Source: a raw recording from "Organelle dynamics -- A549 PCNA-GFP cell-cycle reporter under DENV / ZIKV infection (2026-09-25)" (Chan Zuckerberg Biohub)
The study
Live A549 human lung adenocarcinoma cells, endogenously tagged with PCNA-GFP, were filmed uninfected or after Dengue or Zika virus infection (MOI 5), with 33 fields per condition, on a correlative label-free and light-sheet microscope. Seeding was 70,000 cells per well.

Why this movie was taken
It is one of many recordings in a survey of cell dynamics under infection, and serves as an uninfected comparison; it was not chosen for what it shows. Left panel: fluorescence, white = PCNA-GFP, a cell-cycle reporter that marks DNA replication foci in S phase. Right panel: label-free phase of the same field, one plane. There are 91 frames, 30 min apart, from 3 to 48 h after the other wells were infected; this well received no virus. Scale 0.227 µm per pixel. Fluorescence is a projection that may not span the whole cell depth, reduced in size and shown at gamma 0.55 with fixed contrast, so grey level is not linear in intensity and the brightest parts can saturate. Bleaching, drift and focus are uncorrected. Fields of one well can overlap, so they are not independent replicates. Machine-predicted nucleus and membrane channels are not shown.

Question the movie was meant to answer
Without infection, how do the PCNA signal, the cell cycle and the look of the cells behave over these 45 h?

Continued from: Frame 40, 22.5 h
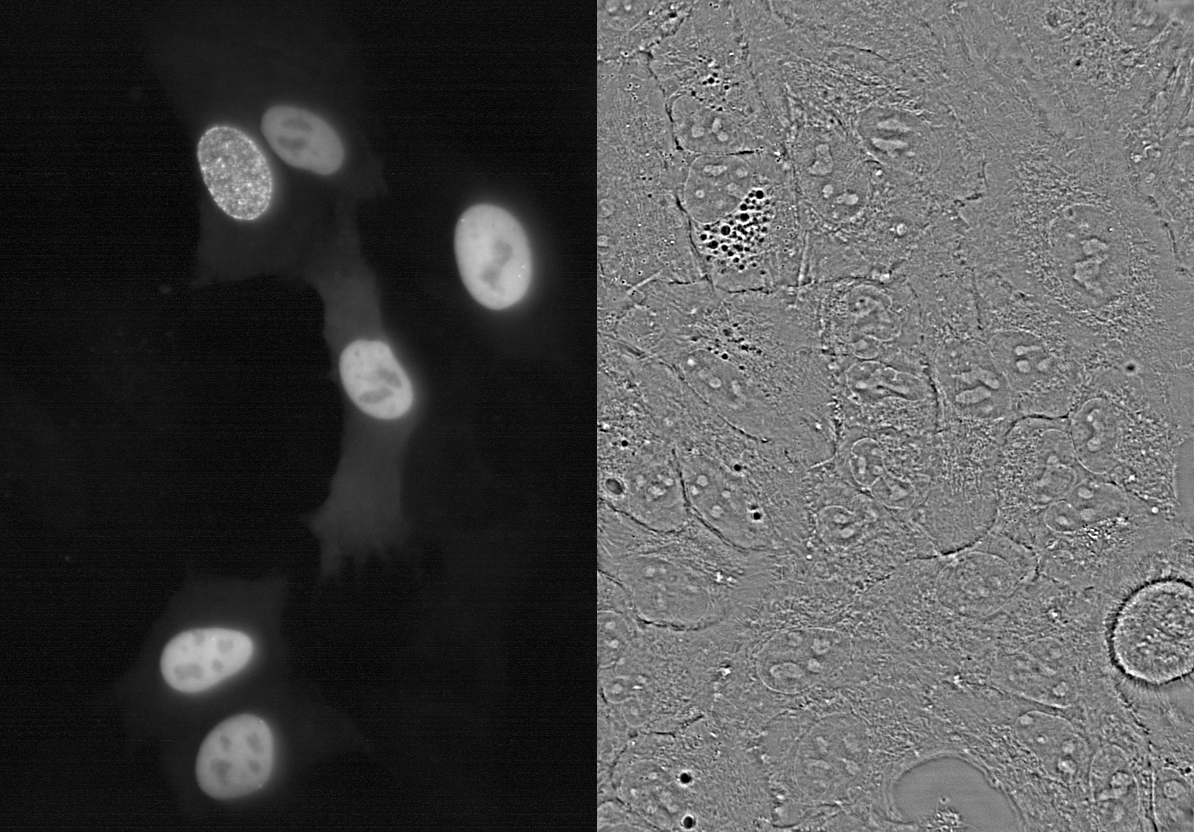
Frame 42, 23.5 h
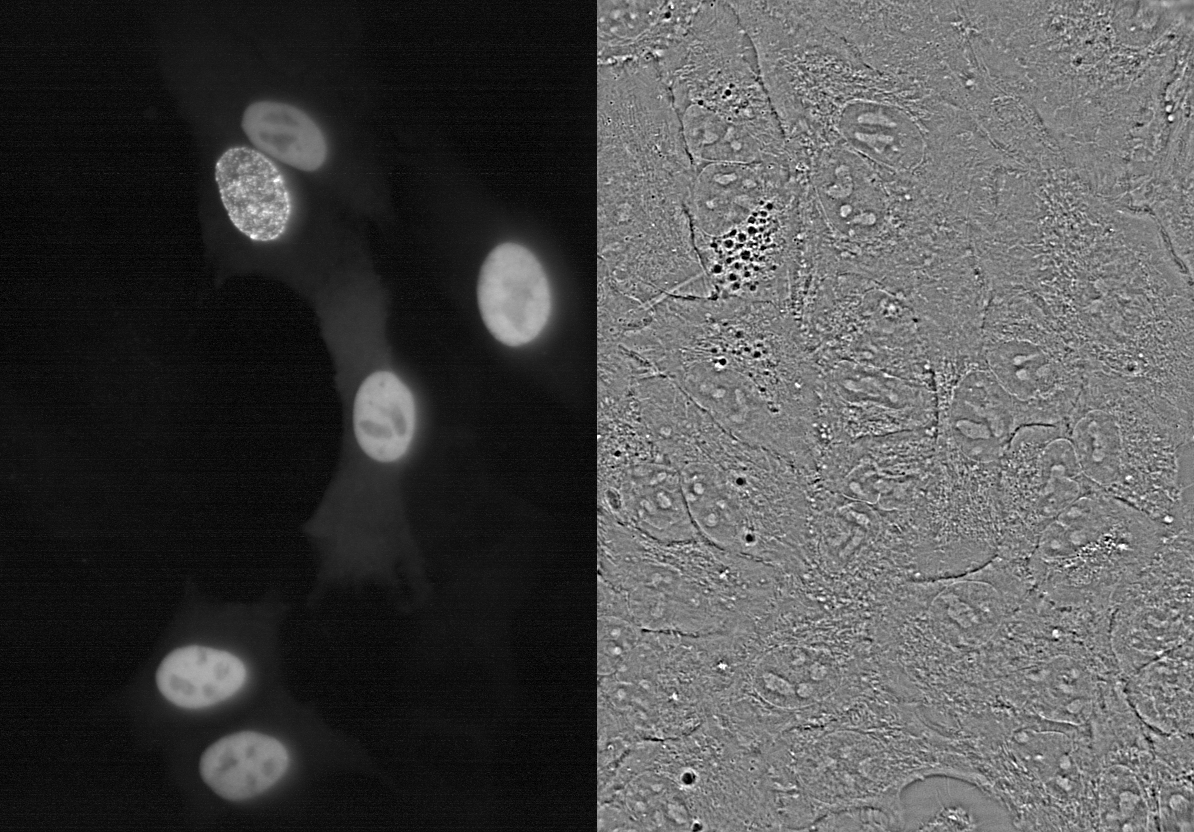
The right-hand cell clears the last sign of replication. The small PCNA foci still present at 22.5 h are gone by 23.0 h, so their clamps were probably unloaded as the last domains finished. By 23.5 h its nucleolar gap has faded, and the nucleus has also become hard to make out in phase. Nucleoli disassembling in late G2 or prophase would explain this, but it is only about 1.5-2 h past bulk S, and a shift in nuclear height or focus could do the same. PCNA remains nuclear, so the envelope is intact.

The earlier daughter, about 12 h into S, gathers PCNA into coarser clusters and brighter rim foci, suggesting a move from mid toward late S. The other nuclei stay smooth: the pair beside the gap in G2, and the central cell's daughters in G1 for at least 6.5 h.

The rounded PCNA-dim cell at the right edge was indeed mitotic: it is two bodies at 23.0 h, and both have flattened by 23.5 h.

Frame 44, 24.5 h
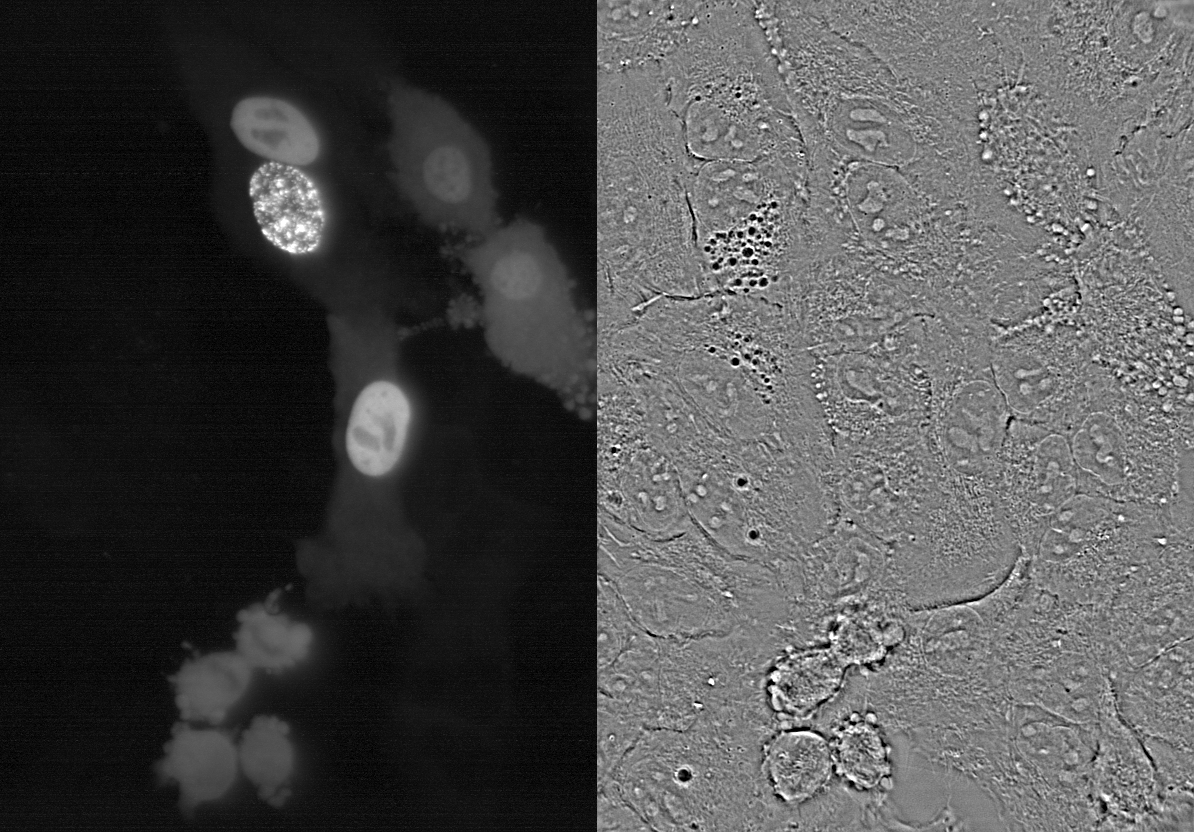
Three G2 cells pass through mitosis almost together. The right-hand cell and both cells beside the gap had intact nuclei at 23.5 h. By 24.0 h their envelopes had broken down, with PCNA spread evenly through the retracting or rounded bodies, and by 24.5 h each had become two. The right-hand daughters are further along: they are spreading, with blebs at their margins, around re-formed nuclei that already hold slightly more PCNA than the cytoplasm. The four bodies beside the gap are still blebbing, with no clear nuclear PCNA, so they are probably in late mitosis or cytokinesis.

The right-hand cell's fading nucleoli were therefore probably prophase. Its envelope broke down only 0.5-1.5 h after its last foci disappeared. Separate rounding and division settle that the gap pair were two cells; their G2s lasted about 2.5-3.5 h (upper) and 1.5-2.5 h (lower).

The earlier daughter, about 13 h into S, develops larger, brighter foci typical of late S. The central cell's daughters remain in G1, now at least 7.5 h.

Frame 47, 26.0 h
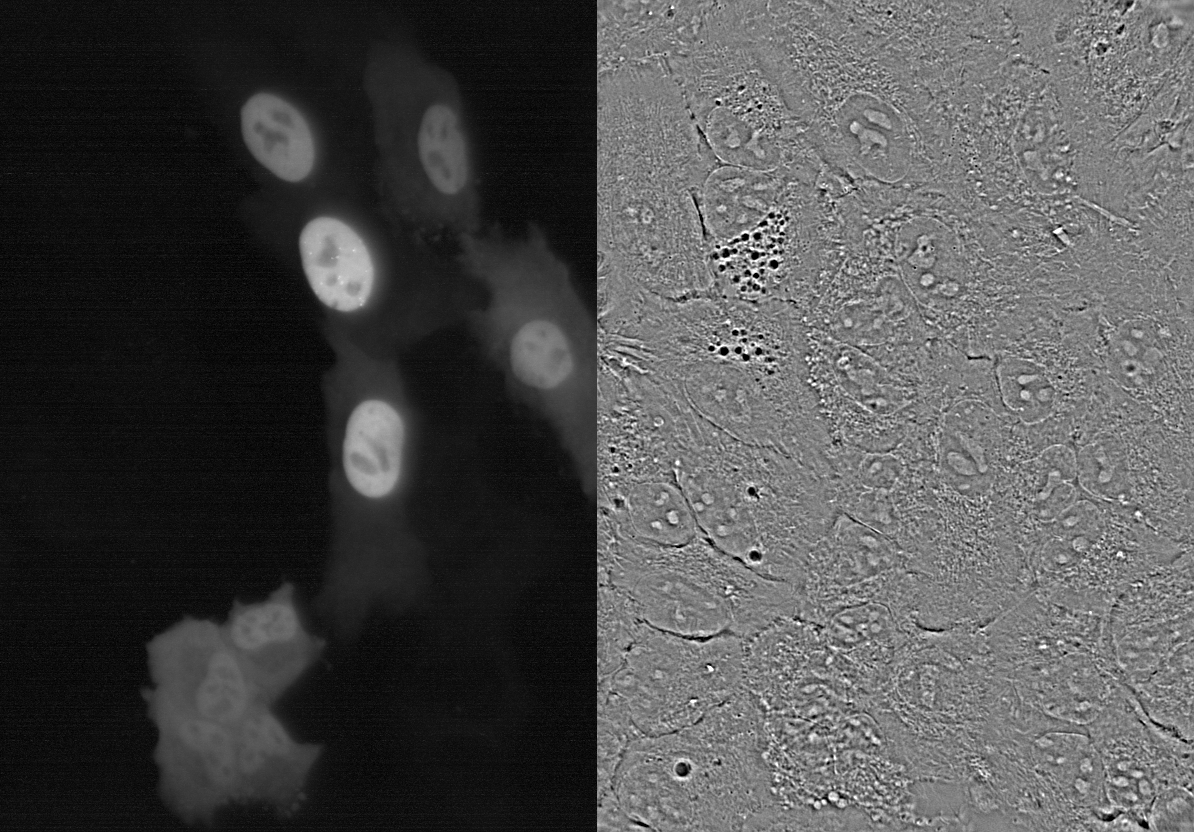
The earlier daughter completes bulk replication and enters G2. By 25.5 h nearly all its PCNA sits in large, bright late-S foci against a dark nucleoplasm. By 26.0 h the nucleoplasm is bright and smooth with nucleoli showing again, as clamps unload into the soluble pool, and a few tiny foci probably mark the last unfinished domains. Its S phase lasted about 13.5-14.5 h, close to the earlier three, after a G1 of 6-7 h.

All six new daughters are entering G1. The right-hand pair lose their blebs and spread, and nucleoli reappear as dark gaps in enlarging nuclei by 25.0-25.5 h. The cells beside the gap flatten by 25.0 h, when nuclei are only just discernible, and become distinct by 25.5-26.0 h, with PCNA still abundant in the cytoplasm. Import there is later, perhaps also less complete, and their spreading has nearly closed the gap.

The central cell's daughters remain smooth at 9 h or more, already a longer G1 than the earlier daughter's, so G1 length varies between these uninfected cells.

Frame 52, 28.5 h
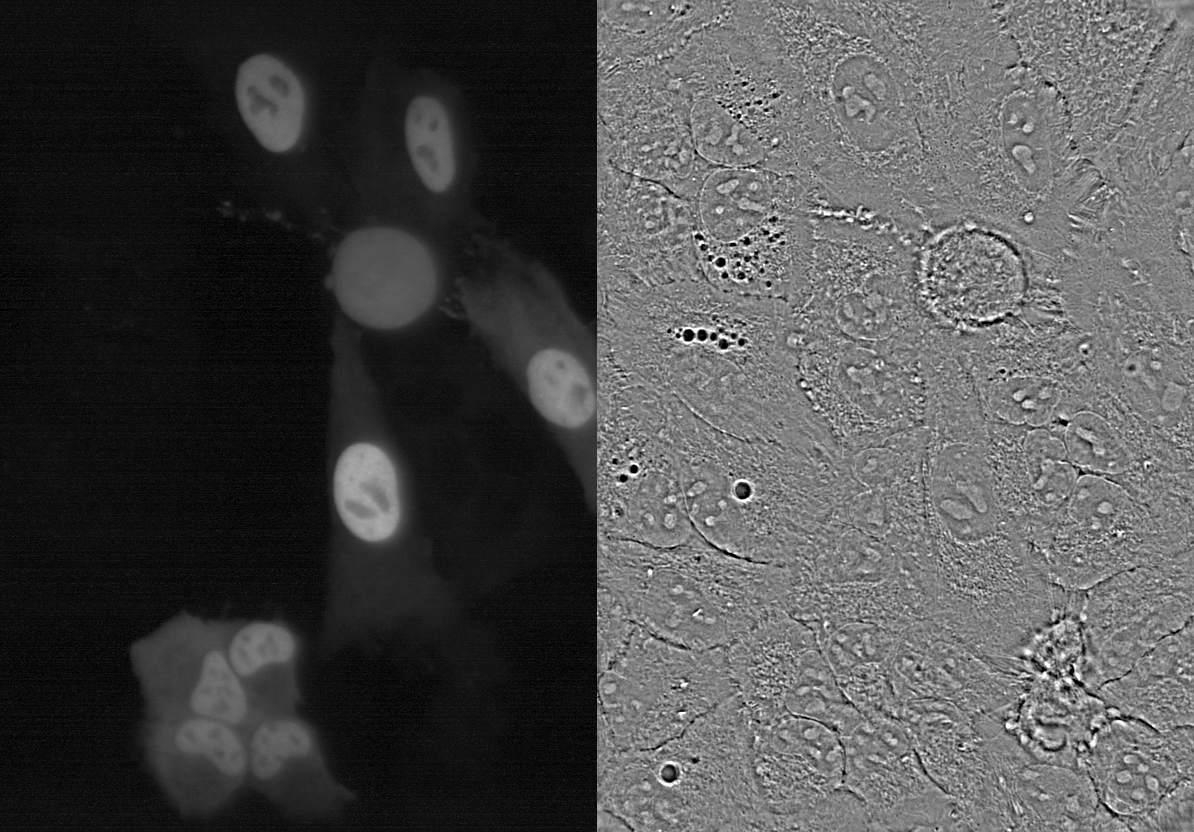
The earlier daughter completes its own cycle by entering mitosis. Its last tiny foci disappeared between 26.0 and 26.5 h. Nucleoli were still visible in an intact nucleus at 27.5 h, but by 28.0 h PCNA was even throughout a retracting, teardrop-shaped cell, so the envelope broke down within that half hour. By 28.5 h the cell is round and tethered by beaded retraction fibres, with no metaphase plate resolved. Its G2 lasted about 1.5-2.5 h, and birth to envelope breakdown took about 23 h, the first nearly whole cycle followed here.

The six newer daughters continue G1 with no replication foci. PCNA rises in the gap-side nuclei relative to their cytoplasm, suggesting continuing import. The central cell's daughters also lack clear foci, at least 11.5 h after their nuclei re-formed.

PCNA-dim cells keep cycling: one rounded at 26.5 h, was two by 27.0 h and flat by 27.5 h; another rounded at 28.0 h and is two blebbing bodies at 28.5 h. A left-edge cell also rounded and flattened, probably after dividing.

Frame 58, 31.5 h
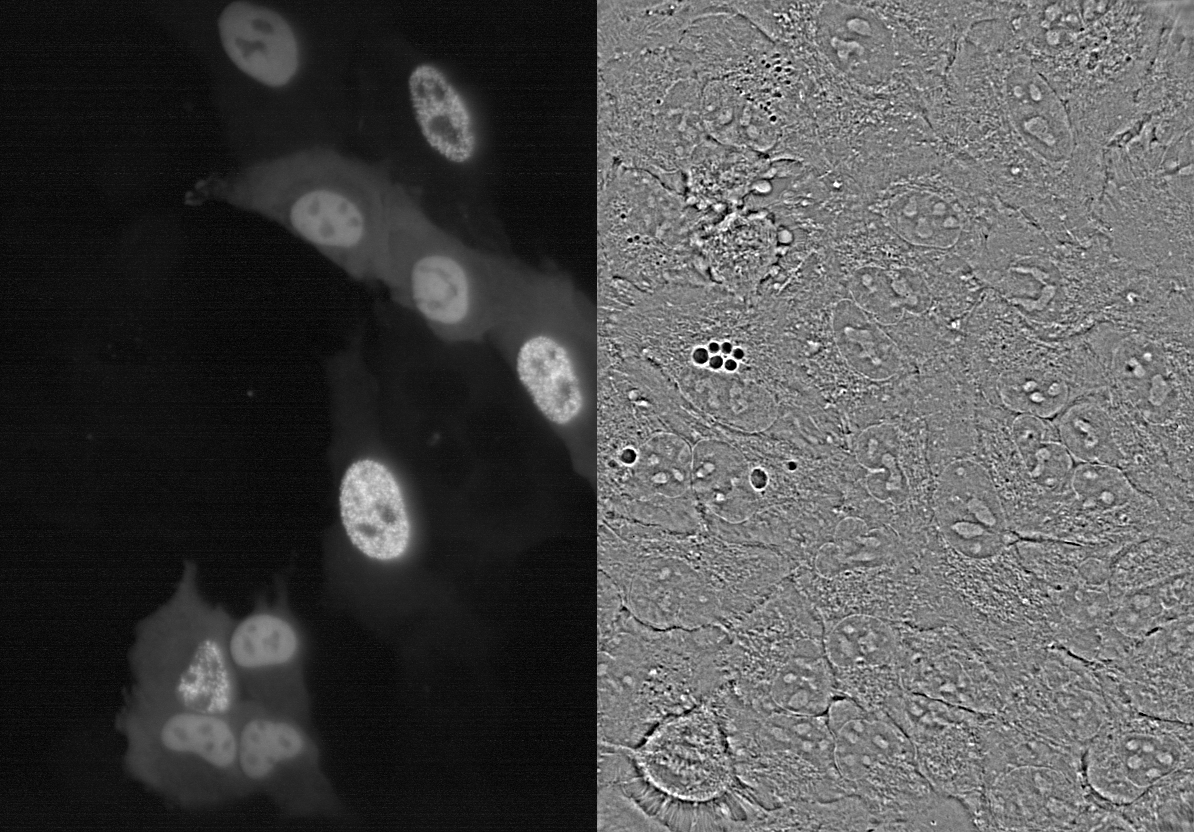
Four nuclei enter S phase as PCNA loads from the soluble pool onto replication sites. The large nucleus below the mitotic cell turns focal between 28.5 and 29.0 h, its right-edge neighbour by 29.0-29.5 h, and a nucleus near the top by 30.0 h. In the first, clumped foci become finer and more even by 31.5 h, repeating the early-S change seen before. The large nucleus is the central cell's lower daughter, so its G1 lasted about 11.5-12.5 h. The right-edge and near-top nuclei are the right-hand cell's two daughters, with G1s of only about 4-5.5 and 5-6 h. The still-smooth topmost nucleus is the central cell's other daughter, at least 14.5 h into G1 while its sister replicates. One gap-side nucleus follows by 31.0 h, after a G1 of about 5-6.5 h, while the other three stay smooth.

The mitotic cell divides: by 29.0 h its two daughters have re-formed nuclei that already concentrate PCNA. As they spread, their nuclei enlarge and nucleolar gaps sharpen, indicating early G1.

A PCNA-dim cell rounds by 31.0 h and is two blebbing bodies at 31.5 h, when another has rounded on retraction fibres, probably entering mitosis.

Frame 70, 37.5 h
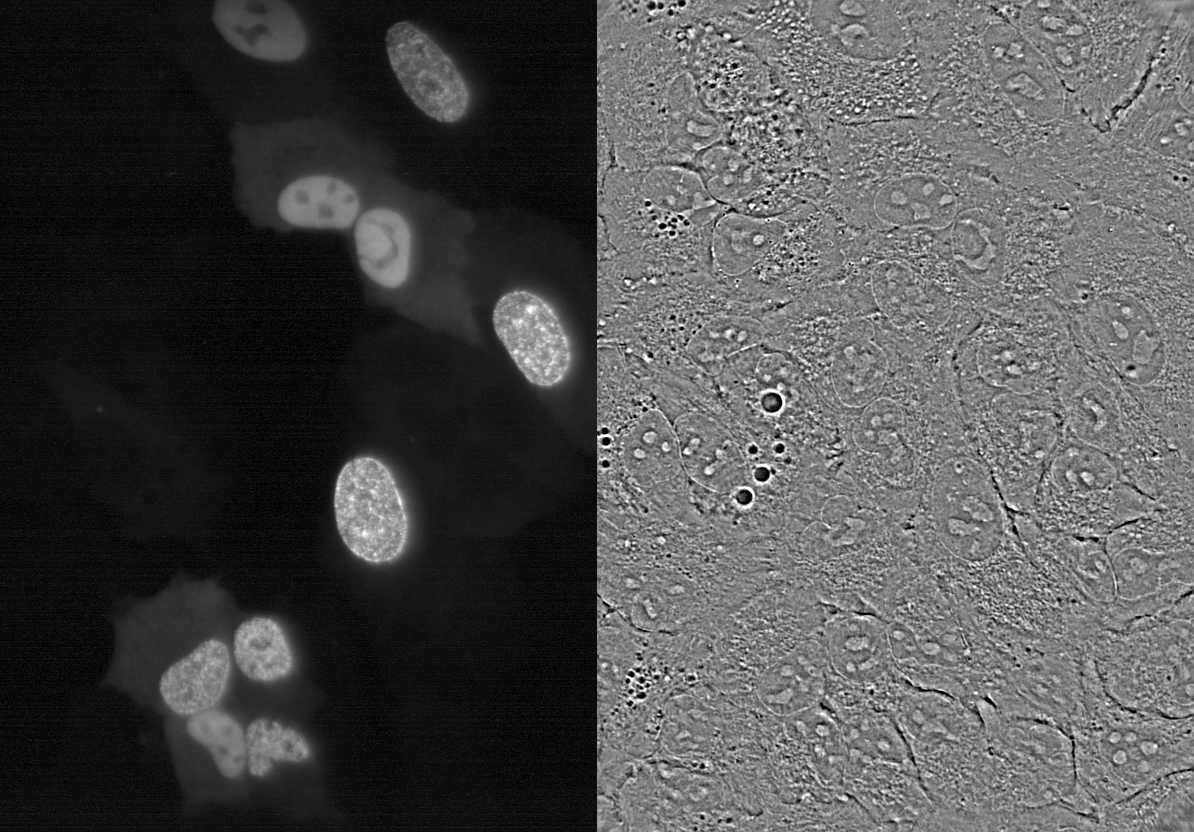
The three S-phase nuclei outside the gap-side group move deeper into replication. In the large nucleus and its right-edge neighbour, foci fill in over the nucleoli by about 35.5 h, then coarsen, and PCNA lines the nuclear rim by 36.5-37.5 h. This suggests mid S turning toward late S, 8-9 h after entry. The nucleus near the top has also enlarged, but keeps finer foci.

Two more gap-side nuclei load PCNA between 33.5 and 34.0 h, initially in clumps that become more even, after G1s of roughly 8-9.5 h. Their fourth companion stays smooth, so G1 there already exceeds 11 h. The pair born at 29.0 h also remain smooth, outlasting their mother's 6-7 h G1. The topmost nucleus has now been unreplicated for about 20.5 h and may be quiescent. Its PCNA has roughly halved since about 20 h while the 29.0 h pair brightened, and in other cells falling PCNA marks cell-cycle exit (PMC5464964), although this nucleus has also drifted to the field's dimmer edge.

A PCNA-dim cell rounded at 33.5 h shows faint signal throughout its body, supporting low tagged expression. The area is flat again by 34.5 h, though division is not resolved.

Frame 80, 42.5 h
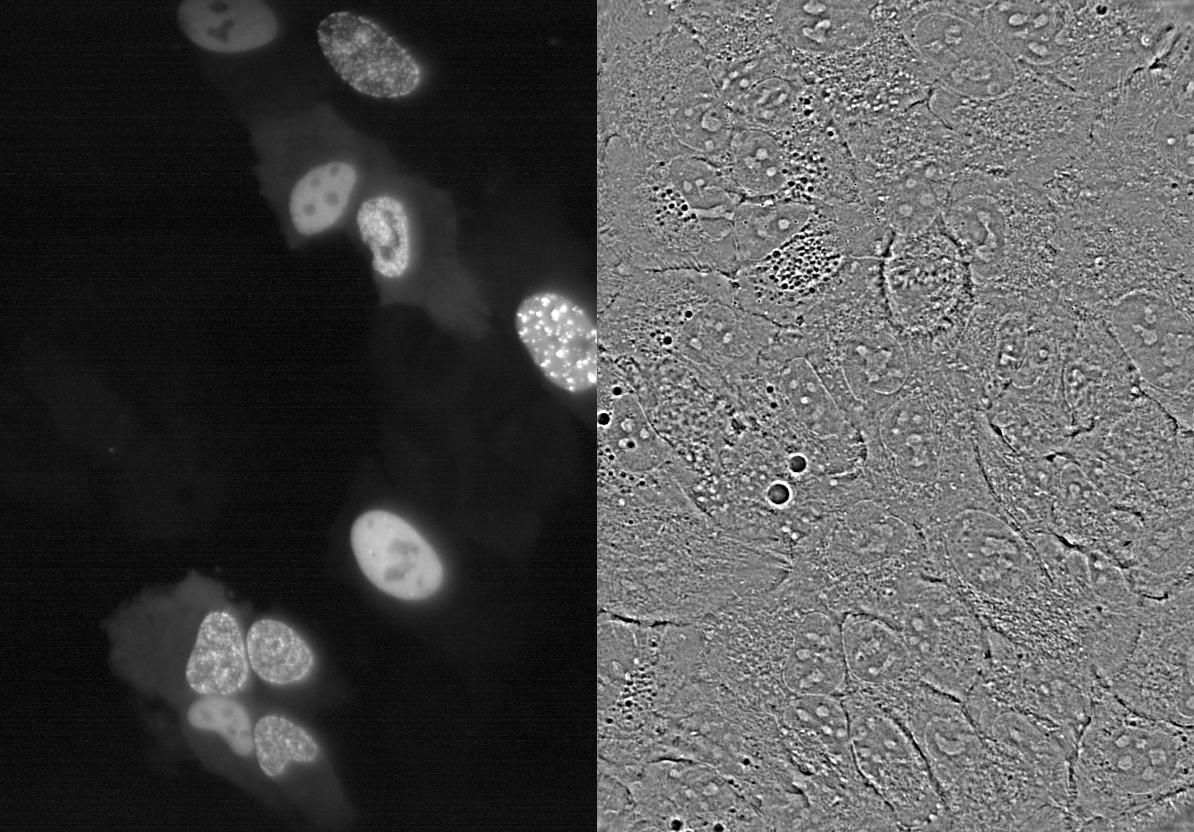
The large nucleus finishes bulk replication and enters G2. As late-replicating domains take over, its PCNA gathers into larger, brighter foci against darker nucleoplasm through 41.5 h. By 42.5 h the signal is smooth around clear nucleoli, as clamps return to the soluble pool. Its S phase lasted about 13-14 h, close to earlier cells. The right-edge nucleus trails it: large late-S foci remain, but its nucleoplasm has brightened, so unloading has probably begun. The nucleus near the top has sharper, more separate foci, suggesting mid to late S.

One of the pair born at 29.0 h starts S at about 39.5-40.0 h, after a G1 of about 10.5-11 h, with foci surrounding its ring-shaped nucleolus. Its sister is still smooth at 13.5 h, so G1 differs even between sisters. The fourth gap-side nucleus and the topmost one, the latter unreplicated for about 25.5 h, also stay smooth, in prolonged G1 or quiescence, while the other three gap-side nuclei keep replicating.

PCNA-dim cells divide in a cluster: three rounded cells at 40.0 h have become at least four bodies by 40.5 h and a patch of small flattening cells by 41.0 h. Another has rounded on retraction fibres by 42.5 h.

